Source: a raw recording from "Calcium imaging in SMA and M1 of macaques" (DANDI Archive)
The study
The authors gave rhesus macaques AAVs expressing the calcium indicator GCaMP6f, mainly in projection neurons, in deep layers of the supplementary motor area (SMA) or primary motor cortex (M1). They imaged through an implanted gradient-index lens with a head-mounted one-photon miniscope, at rest or during arm reaching, to study single-cell activity, synchrony between cells and sequential activation.

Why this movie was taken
It is one of many recordings collected to compare activity across areas and conditions. Here: SMA of awake male macaque U, 4 years old, at rest, with no task or stimulus. GCaMP6f brightens as calcium rises with firing. Left: raw fluorescence, mostly out-of-focus glow. Right: the same field as dF/F above each pixel's 25th percentile, spatially band-passed to remove glow, black 0 to white +1.6%; fine speckle is noise, and tissue movement can outline blood vessels or steady spots. 150 frames, about 0.2 s apart (4 raw frames averaged, about 20 Hz), 0 to 29.77 s. Pixels binned 4x4, axes swapped; scale not recorded. No motion or bleaching correction. The excerpt was placed around one randomly chosen event in the authors' table; it may look uneventful, and brief transients are blurred by averaging.

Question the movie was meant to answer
Do individual SMA neurons show calcium changes while the animal rests, and if so where, when, and together or separately?

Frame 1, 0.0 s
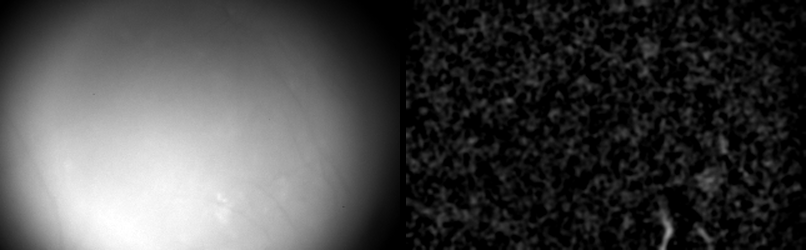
These are deep-layer neurons of the supplementary motor area, mainly projection neurons, in an awake macaque sitting at rest. SMA sends output to M1, striatum, brainstem and spinal cord, and other work ties it to internally triggered movements [PMC6890803], so its cells need not be silent without a task. When a neuron fires, voltage-gated channels admit calcium, GCaMP6f binds it and brightens; pumps, exchangers and buffers then clear it. In other preparations a burst gives a rise within about a tenth of a second and a decay over several tenths or longer, so the test is whether compact, soma-sized spots brighten and fade this way, alone or together.

One neuron may already be gaining calcium as the recording opens: a faint, soma-sized patch, set apart from a small cluster of bright resting spots, stands well above the speckle that fills the rest of the dF/F field. One frame cannot show whether it is rising. Labelled tissue is widespread, since the raw view holds diffuse fluorescence from out-of-focus cells and neuropil, and the cluster may be somata with high resting fluorescence. Thin dark lines are probably blood vessels absorbing light. The strongest dF/F signal is a narrow, curved streak beyond the cluster, too elongated for a soma; blood passing along a vessel, or the vessel shifting, is likelier than firing, though a labelled process cannot be excluded from one frame.

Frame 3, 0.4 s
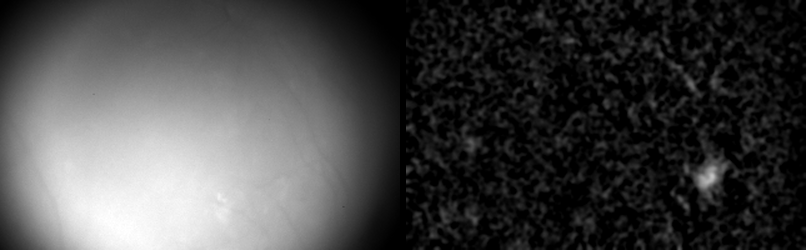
One neuron appears to be firing while its labelled neighbours show no comparable rise. A compact, roughly round patch, set apart from the bright resting cluster, was faintly raised at 0.0 s, stood out at 0.2 s and is brightest now. Its position held while its signal climbed, as expected of a soma filling with calcium. An isolated spike usually gives GCaMP6f a quick rise and then decay, so this continued climb probably reflects several spikes whose calcium entry outpaces clearance. Because the patch was already raised in the first frame, firing probably began just before the recording. The rise is only around 1%, partly because out-of-focus glow dilutes it. The patch's soft edge may be scattered light, proximal dendrites or an overlapping cell.

The curved streak was gone by 0.2 s, far too brief and too narrow for a somatic calcium transient, which favours something passing in a blood vessel. Thin lines elsewhere now follow vessels too, so a decay in place would strengthen the case that the round patch is firing.

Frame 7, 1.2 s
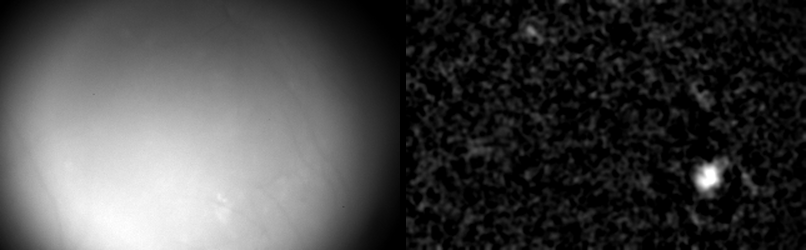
The same neuron is still gaining calcium, about a second after the recording began, so it is probably firing a sustained train rather than one brief burst. GCaMP6f would already be decaying after a single short burst, so entry through voltage-gated channels must still be matching or exceeding clearance. The soma-sized core brightens from 0.4 to 0.8 s, then reaches the display ceiling, and its saturated area is slightly larger by 1.2 s, though the climb is slowing.

A second, distant neuron probably starts firing now. A compact spot across the field is barely raised at 1.0 s and well above its noise at 1.2 s, roughly a second after the first cell was already rising. Two frames are few, so a fade in place is needed to confirm it.

The first cell's core stays in place while thin lines around it change from frame to frame along dark vessels, and the tissue itself shifts by no more than about one percent of a soma width, so movement does not explain the cell's signal. A short extension from one side, clearest at 1.0 s, could be a proximal dendrite, but a vessel line joins it at 0.8 s, so the vessel is as likely.

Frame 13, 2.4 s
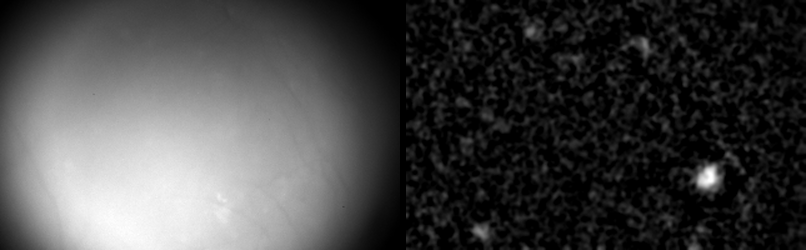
The first neuron has passed its peak and calcium is now probably being cleared faster than it enters. Its signal peaks around 1.4 to 1.6 s, then falls by about a fifth to a quarter by 2.4 s without moving. GCaMP6f usually decays faster after a brief burst, so firing may be tapering rather than stopped, though clearance slowed by a heavy calcium load or strong buffering could equally prolong the signal. The side extension curves into a thin, changing line at 1.6 s, which favours the adjoining vessel over a dendrite.

The distant cell behaves as a second neuron: it peaks at 1.4 s, then fades in place to about 60% of its peak by 2.4 s, as after a short burst. A third compact spot, far from both, appears at 1.8 to 2.0 s, is brightest at 2.2 s and is dimmer by 2.4 s, so it is probably another cell. Their staggered onsets suggest separate firing, with overlapping signals, rather than a synchronous volley. A hooked patch at 2.4 s is still ambiguous.

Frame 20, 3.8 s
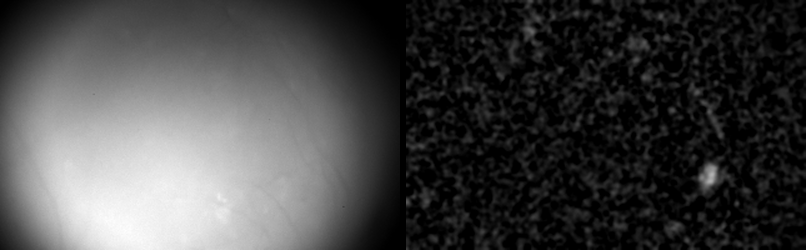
The first neuron is unloading calcium slowly. Its core falls below the display ceiling and keeps dimming without a true plateau, to a little under half its peak by 3.8 s, roughly as a single exponential with a time constant near 2.7 s. In other preparations GCaMP6f loses most of a brief burst's signal within about a second, so either occasional spikes still admit calcium or this cell clears it slowly because of strong buffering or a large load. A smooth fall does not by itself show continued firing.

The other two active cells clear at different rates. The compact spot near the far edge falls with a time constant near half a second and is close to noise by about 3.4 s, consistent with a short burst and fast clearance. The distant neuron that peaked at 1.4 s dims much more slowly and still holds about a third of its peak at 3.8 s. The hooked patch vanishes by 2.6 s, giving little support for another neuron.

The thin streak at 2.8 and 3.8 s follows a dark vessel in the raw view and comes and goes. The surrounding tissue barely shifts, so blood passing along the vessel is likelier than movement.

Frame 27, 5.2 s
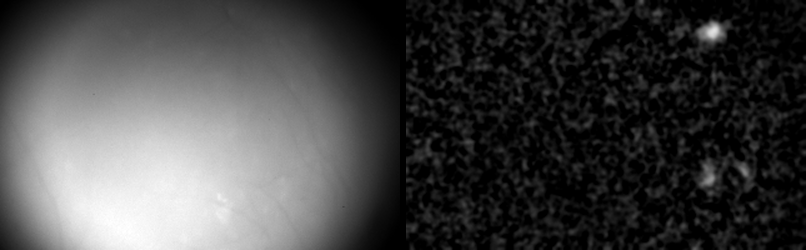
Another neuron starts firing while the first is still clearing calcium, so their signals overlap but their onsets are more than four seconds apart. The new cell, across the field from the first, is near noise through 4.0 s, faintly raised at 4.2 s and definite at 4.4 s. It is a clear soma-sized spot by 4.8 s and brightens in place to 5.2 s. A climb lasting about a second suggests several spikes whose calcium entry outpaces clearance, as in the first cell, rather than one isolated spike.

The first neuron keeps dimming to about 28% of its peak by 5.2 s, with a slight shoulder from about 4.6 s. That fits sparse or ended firing plus slow clearance; the movie cannot separate these. The distant neuron active since 1.2 s sinks towards noise by about 5 s.

The thin line between the two cells at 4.8 and 5.0 s advances along a dark vessel and has moved on by 5.2 s. That is what a gap between light-absorbing red cells would do as blood carries it, and it rules out a connecting axon. The small patch beside the first neuron at 4.2 and 5.2 s lies on the same vessel, so blood is likelier there than another active cell.

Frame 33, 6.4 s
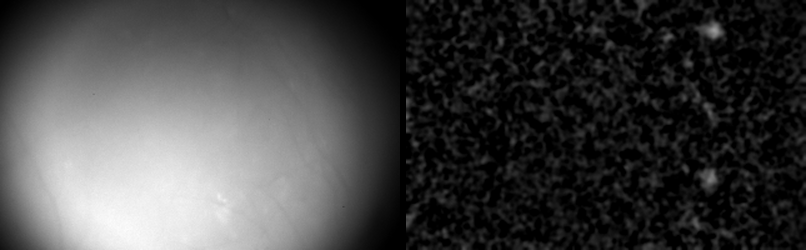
The second strongly active neuron has passed its peak and is now clearing calcium, so its firing has probably slowed or stopped. Its soma-sized spot is brightest around 5.2 to 5.4 s, then dims in place to a little over half by 6.4 s. It climbed for about a second, against at least 1.4 s in the first neuron, and never saturated over as large an area, which suggests a shorter or weaker spike train. Its fall is smooth, with a time constant near 2 s, so late spikes are not needed to explain it, though they remain possible.

The first neuron lingers near a quarter of its peak. Its decline is slightly slower than a single exponential between about 4.6 and 6.0 s, which a few sparse spikes could cause, and then continues. Its flicker at 6.2 and 6.4 s is too small to claim renewed firing.

No further neuron clearly joins. The streak near the first cell at 5.6 s lasts one frame and the line between the cells appears only at 6.4 s; both lie along vessels, so passing blood is the likelier source.

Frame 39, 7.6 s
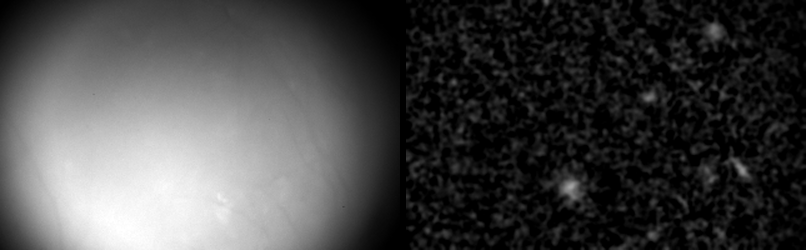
Another neuron begins firing, on the opposite side of the bright resting cluster from the first active cell. Its soma-sized signal is absent through 6.8 s, barely raised at 7.0 to 7.2 s, clear at 7.4 s and strongest at 7.6 s. GCaMP6f can climb within about a tenth of a second after one short burst, so a rise across three frames probably reflects several spikes. Its onset comes more than two seconds after the second strong cell's, again favouring separate activation.

That second cell keeps clearing calcium steadily, to about 40% of its peak near 7.2 s and a third by 7.6 s, without a pause that would call for extra spikes. The first neuron is fainter still but has not returned to baseline; it keeps about 15% of its peak at 7.2 to 7.6 s, spread over the same soma-sized area.

A small compact spot between the new cell and the second appears only at 7.6 s; it may be another neuron's onset, though it lies close to a vessel. The streak beside the first cell follows a vessel and is probably passing blood.

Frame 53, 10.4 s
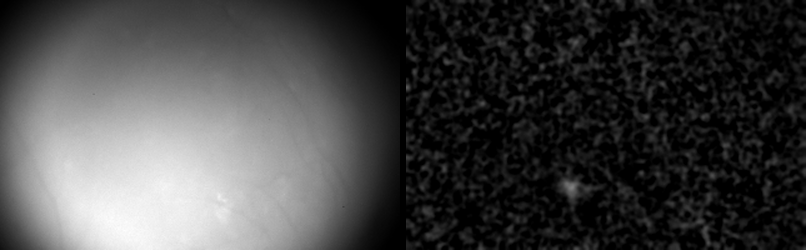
The third strongly active neuron, the one that began firing near 7.2 s, peaks at about 8.0 s and then slowly clears its calcium. Its soma-sized spot dims smoothly in place to about 60% of its peak by 10.4 s. The rise took about a second, while the fall has a time constant near 4 s, twice that of the second cell. Continued firing at a falling rate could slow it, but the same site shows an equally slow decay in another recording of this field, so slow clearance particular to this cell is the simpler reading.

It is not alone. The distant neuron that fired at 1.2 to 1.4 s brightens again at 8.2 s in exactly the same place, to roughly a third of its earlier rise, then fades by about 9.6 s: a second, smaller burst from one cell. The second strong cell fades gradually and still keeps about a sixth of its peak near 9.2 s, and the first keeps a few percent. These signals overlap, but the two new onsets are about a second apart, which argues against a shared volley.

The small spot at 7.6 s dims and is gone by 8.4 s, so a brief burst there remains unproven. The streaks at 8.0 to 9.4 s lie along dark vessels and shift along them, as passing blood would.

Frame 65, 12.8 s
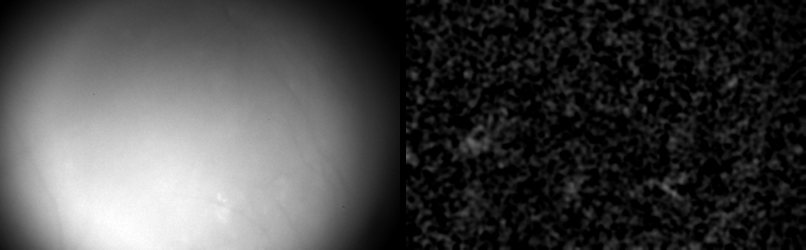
The third strong neuron keeps clearing calcium smoothly. Its soma-sized spot falls from about 60% of its peak at 10.4 s to just under half near 12.0 s and a third at 12.8 s, with no plateau and no later break. That course fits slow clearance after firing that had already ended, with no need for sparse spikes, though they cannot be excluded.

As it fades, calcium may be rising elsewhere. A weak, broad patch, farther from the bright resting cluster and on the other side of the field from the second strong cell, is absent at 12.0 s, present at 12.4 s and stronger at 12.8 s. It is not any of the three strong cells. Its diffuse edge suggests a neuron below focus or local neuropil.

The short streaks pass from one vessel segment to the next while neighbouring segments stay dark. Tissue motion should outline many vessels together, and the tissue hardly shifts, so gaps between light-absorbing red cells passing through are the better explanation.

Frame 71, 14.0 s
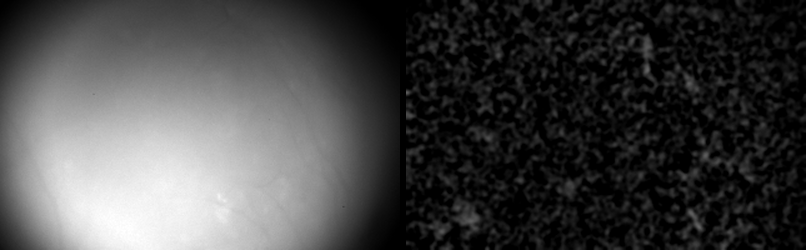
Another neuron probably fires a modest burst, well beyond the third cell from the bright resting cluster. Its signal is faint at 12.8 to 13.0 s, brightens in place to a soft soma-sized patch by 13.4 s, and has lost only about a fifth of its rise by 14.0 s. It lies about one soma width from the compact spot that flashed at 2.2 s, so the two are probably close neighbours and not one cell. The low amplitude and soft edge suggest a short spike train or a cell below focus.

The third strong cell is still about a quarter of its peak above baseline at 14.0 s, a residual calcium tail in a cell that clears slowly. The broad patch from 12.8 s stretches and shifts at 13.0 s, then is gone by 13.4 s, so a single soma looks unlikely there; neuropil or an out-of-focus source remains possible.

The bright streaks now clearly travel. One advances along a dark vessel through 13.6 s, while another moves past the cluster toward the field edge. This supports passing plasma gaps or white cells, which absorb less light than packed red cells, over vessel movement or neuronal calcium.

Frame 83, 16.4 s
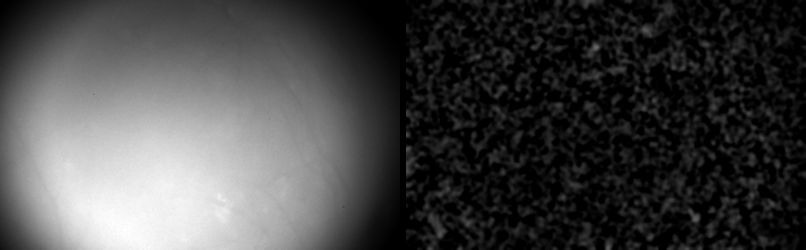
The active neurons are mostly winding down, and no new cell clearly starts firing. The neuron beyond the third cell clears its modest calcium load slowly: averaged over its soma-sized area, the patch keeps about half its peak at 15.0 s and still some 40 to 50% near 16.0 to 16.4 s, although single frames look close to speckle. A weak rise with a tail this long shows that slow decay does not need a large calcium load; slow clearance in that cell, or a few added spikes, would both explain it.

The third cell also remains measurable in place, at about 16 to 20% of its peak, so its calcium has been falling smoothly for eight seconds. Two small spots at 16.4 s are unproven; one lies where a vessel streak ran at 14.0 s.

Streaks keep recurring along the same vessel segments, as at 14.8 to 15.2 s and 16.0 s, with nothing distinct at 15.6 s. Intermittent gaps between red cells fit this, because each streak reaches the downstream part of its vessel later than the upstream part, while the surrounding tissue stays still.

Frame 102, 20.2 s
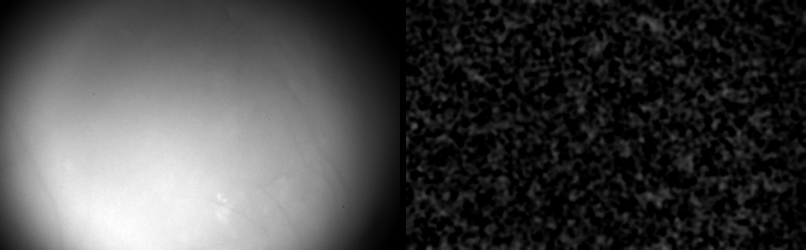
No labelled neuron clearly starts firing in this interval: none shows a compact rise that builds and then decays in place. The first two strong cells are back at baseline, while the third is still finishing its slow clearance, visible only when its soma-sized area is averaged, at about 12% of its peak near 18 s and 8% near 20 s. Activity therefore looks episodic, with a lull of several seconds shared across the field. That does not make the cells silent. In other GCaMP6 recordings made under population-imaging conditions, often fewer than a tenth of isolated single spikes were detected [PMC8060029], out-of-focus glow dilutes them further here, and steady firing would be absorbed into each pixel's baseline.

Both small spots from 16.4 s are gone by 17.0 s, so they give little support for new firing. Soft patches around 18.4 s and 20.2 s barely exceed the speckle and do not hold a position as a soma would.

The most distinct signals are short, elongated segments at 17.6 and 19.0 s, lying along a dark vessel near the field edge. Blood flow explains these better than neuronal calcium, and they are weaker than the streaks near 14 s.

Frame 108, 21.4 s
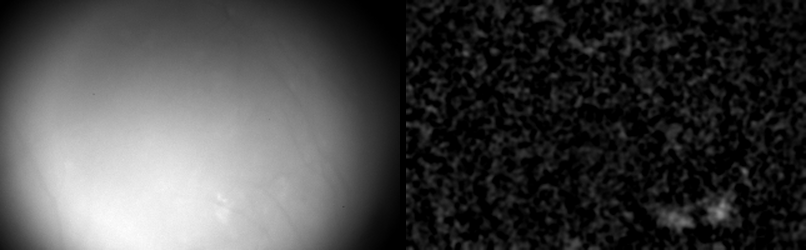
The lull is interrupted here, with two nearby patches gaining calcium almost together, beyond the bright resting cluster on the first neuron's side. Neither is distinct from speckle through 20.8 s; only a small spot shows between their later positions at 21.0 s, and both patches are clear by 21.2 s. One then brightens in place to 21.4 s, as a neuron firing several spikes would. The other stays in roughly the same area but stretches sideways, so it is a weaker case for one soma and could be overlapping cells or neuropil.

If both are neuronal, this is the first clear near-simultaneous onset here, within about 0.2 s, unlike the staggered strong cells. Shared synaptic input could recruit neighbours this way, but the soft edges suggest sources below focus. The tissue hardly shifts, so movement is an unlikely cause; a blood-flow signal is harder to exclude, because the thin segment at 21.2 s follows a dark vessel and is gone by 21.4 s. A slow decay in place would favour neurons.

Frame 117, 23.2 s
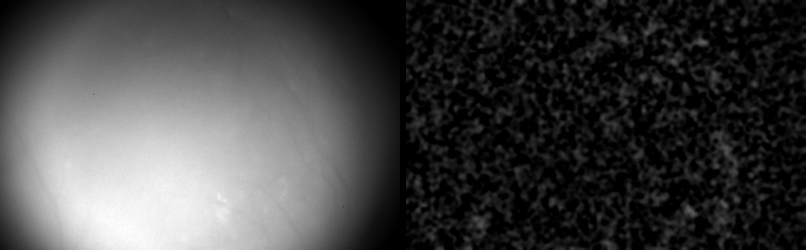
The paired activation beyond the bright resting cluster was brief, and the labelled neurons return to near-quiet within about half a second. The rounder patch still has a distinct core at 21.6 s, falls to a faint spot in the same place by 22.0 s, and leaves weak haze there that flickers through 23.2 s. A neuron clearing calcium after a short burst would fade this way, faster than the three strong cells did. The haze could be residual calcium, sparse spikes or neuropil.

The sideways-stretched patch shrinks sooner and is near noise by 22.0 to 22.2 s, so it remains the weaker case. The pair's near-joint rise and fall in a field that hardly moves fits shared input, though their soft outlines leave the sources uncertain.

The sharp, elongated signal at 22.6 s lasts one frame on a vessel and is too narrow for a soma, so passing blood is likelier. At 23.2 s a weak soft patch also appears far away, on the other side of the cluster, among the sites that flashed at 2.2 s and 13.4 s. It may be the start of another small burst in that group, but one frame cannot show a decay.

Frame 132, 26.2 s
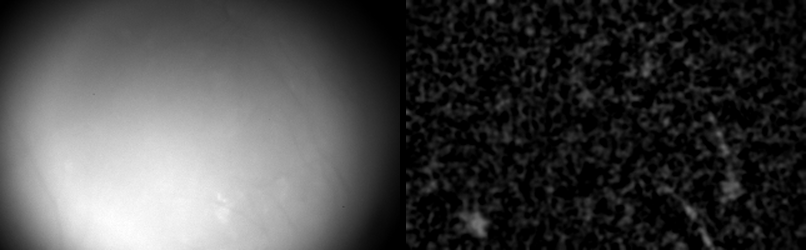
A neuron is probably gaining calcium again on the far side of the third strong cell from the bright resting cluster, well across the field from the pair that rose at 21.2 s. Its soma-sized, soft-edged patch is absent at 25.6 s but clear at 26.2 s. It lies between the sites that brightened at 2.2 s and at 13.4 s, about half a soma width from each, so several overlapping cells probably sit here. The same place brightened weakly at 23.2 to 23.4 s and faded by about 24.4 s, so this looks like its second, stronger burst.

A compact spot beyond the cluster on the first neuron's side rises abruptly at 23.6 s, halves within about 0.6 s and lingers in place through 24.8 s. That fade fits a short burst; its position at the end of a vessel-like line keeps a vascular source possible. A spot near the distant edge stays in place from about 25.0 to 25.4 s before dimming, so a brief burst there is plausible.

Streaks return along two separate vessels at 26.2 s. Each runs along its own vessel, as moving blood would. The broader patch at one streak's end rises in this single frame, so it could be a neuron or part of the streak.

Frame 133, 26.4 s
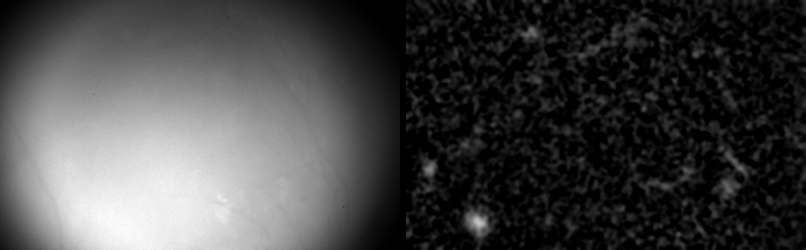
The neuron on the far side of the third strong cell is still gaining calcium, so the 26.2 s rise now looks more like spiking than haze or a passing vascular signal. Its patch brightens in place by 26.4 s and develops a compact, soma-sized core, as expected when several spikes admit calcium faster than it is cleared. The soft rim probably reflects scattered light, overlapping neighbours, or neuropil and proximal dendrites around the soma.

A second compact spot, nearer the field edge on the same side, more than doubles within this one 0.2 s step, at the place that brightened briefly at 25.0 to 25.4 s. The distant neuron that fired at 1.2 s and again at 8.2 s also rises, at exactly the same position and already well above its noise. Three cells are therefore climbing within a few tenths of a second, which shared input could cause.

The vessel-like streaks move on within 0.2 s, as passing blood would. The broader patch at one streak's end stays in place while the streak changes, which strengthens a neuronal source there without settling it.

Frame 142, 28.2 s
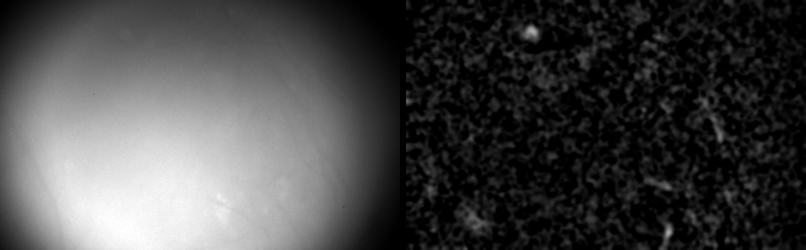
The distant neuron is firing its strongest burst of the recording. Its soma-sized spot brightens sharply in place to a peak at 26.8 s, stays strong through 27.0 s, then dims slowly to about two thirds by 28.2 s. It sits where the smaller events at 1.4 and 8.2 s occurred, and it falls with a similar time constant, near 2 s, as it did after 1.4 s. That repeatability suggests its clearance sets the decay, more than late spikes. Its sharp core suggests a soma near focus.

The neuron on the far side of the third strong cell peaks at 26.6 s, then clears to about 40% by 28.2 s, which fits a modest burst. The cell near the field edge peaks at 26.6 s, with a second small spot just beside it, and fades by about 28.2 s. The broad patch at the streak's end fluctuates but stays raised at the same site through 28.2 s, long after that streak has gone, and the same place shows a clear transient in another recording of this field, so I favour a neuron over a vascular source.

These onsets cluster within about half a second, unlike the staggered strong cells. Shared input could do this, but one coincidence does not establish synchrony.

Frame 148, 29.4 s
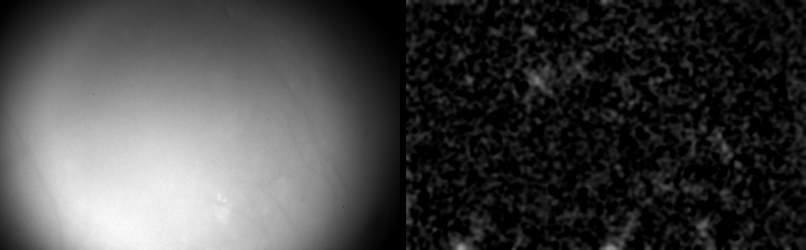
The distant neuron is still clearing its calcium, probably after its firing has stopped. Its compact spot dims in place through 29.0 s and keeps about a third of its peak at 29.0 to 29.4 s, some three seconds after its onset, which matches the slow decay of its first event.

A source nearby, farther inside the field, probably gains calcium too. Its soft patch has been creeping up since about 26 s, becomes distinct at 28.4 to 28.6 s and stays in roughly the same place through 29.4 s. A faint vessel line runs into it, but a signal held this long in place suits a neuron or neuropil below focus better than passing blood. The haze on the far side of the third strong cell lingers until about 29 s, so that cell too clears slowly.

A spot cut off by the field edge beyond that haze builds from 28.6 s and is strongest at 29.2 s. It lies well over a soma width from the earlier cells, so it is probably another neuron. A soft patch beside the bright resting cluster, on the first neuron's side, rises and falls between 28.4 and 29.2 s and may be a further brief event. Another edge signal builds at 29.2 s with a streak, so it may be vascular. New onsets have now spread over several tenths of a second to seconds, which favours mostly separate activity.

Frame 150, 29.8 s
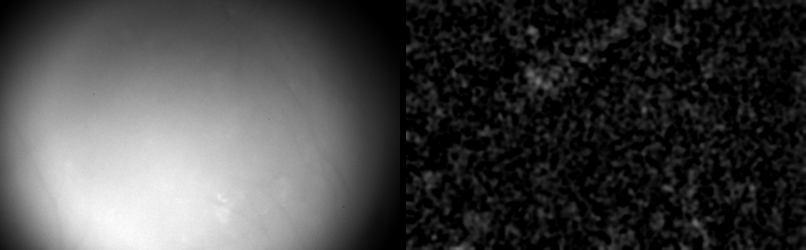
The labelled neurons end the recording with calcium signals mostly falling or lingering, and no new cell clearly starts firing. The soft patch near the distant neuron persists in place and is about as strong as at any earlier time, only broader, so its source below focus may still be active; the clip ends before it declines. The distant neuron still holds about a quarter of its peak, consistent with its slow clearance, though sparse spikes could add to it.

The spot cut off by the field edge falls by half within 0.6 s of its peak, as after a short burst; the tissue hardly shifts, so it has not simply moved out of view. The other edge signal fades with its streak, which favours a vascular source, while short segments along nearby vessels again change within 0.2 s.

Over the whole excerpt, individual SMA neurons very probably do fire at rest, in bursts whose calcium signals last from about one second to more than ten, depending on the cell. At least one neuron fires three times. Onsets are mostly separate, with near-coincidences around 21.2 and 26.2 s that fall short of establishing synchrony.

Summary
Deep-layer SMA neurons, mainly projection cells, admit calcium through voltage-gated channels when they spike. GCaMP6f brightens until clearance outpaces entry. In this resting monkey, a scattered handful of neurons very probably fired in mostly separate episodes. The first was already rising at 0.0 s, peaked near 1.4 s and was measurable to about 12 s. A second strong cell rose from about 4.2 s, peaked at 5.2 to 5.4 s and lasted to about 11 s. A third rose from about 7.0 s, peaked at 8.0 s and took until about 20 s to clear. A distant neuron fired three times in the same place, peaking at 1.4, 8.2 and 26.8 s.

On the far side of the third cell, closely packed sources brightened at 2.2 s, 13.4 s, weakly at 23.4 s, and strongly at 26.6 s. Their positions differ by half to one soma width, so they are probably overlapping neighbours. Few or no onsets were seen from about 14 to 21 s. Two patches rose together at 21.2 s, and from about 26.2 s three or four sources across the field rose within half a second. Streaks along vessels were blood passing, not neuronal calcium.

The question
Largely answered for whether, where and when. Individual SMA neurons very probably do show calcium changes at rest: compact, soma-sized signals build and decay in place at scattered sites. The best evidence is the three strong cells and the distant neuron's repeated events. Several of these sites also show transients in a task recording of the same field, which supports their being cells.

Together or separately is only partly answered. The strong onsets are seconds apart, so those cells became active separately although their signals overlapped. The near-joint rises at 21.2 s and 26.2 s leave occasional joint recruitment possible. A cluster like the second would arise only occasionally by chance at this onset rate, but it was picked out afterwards, and thirty seconds cannot establish synchrony. Weak patches and undetected single spikes leave the number of active cells uncertain.

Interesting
1. Decay speed looked like a property of the cell. Time constants ranged from about 0.5 s to over 4 s; the third cell's was about 4.4 s here and 5.2 s in another recording, and the distant neuron's was near 2 s after both its larger events. Differing buffering, indicator level or clearance would explain this better than sustained firing each time. Confidence is moderate, since each cell gave only one or two usable decays. Many transients per cell, or simultaneous electrophysiology, would test it.

2. The cluster with the brightest resting fluorescence showed no clear transient. These could be silent or steadily firing cells, indicator-overloaded cells with blunted responses, or autofluorescent material. I am fairly sure of the absence at this sensitivity. Longer task recordings, a calcium-insensitive excitation wavelength and histology for nuclear filling would separate these.

3. Streaks travelled one way along two vessels, reaching downstream segments 0.2 to 0.4 s later, at roughly 8 to 13 soma widths per second, while tissue shifted by at most about one percent of a soma width. I am confident this is flow and not movement; gaps between light-absorbing red cells are likelier than white cells, but that is a guess. A plasma dye and faster imaging would decide it, and show how far flow contaminates weak neuronal signals.

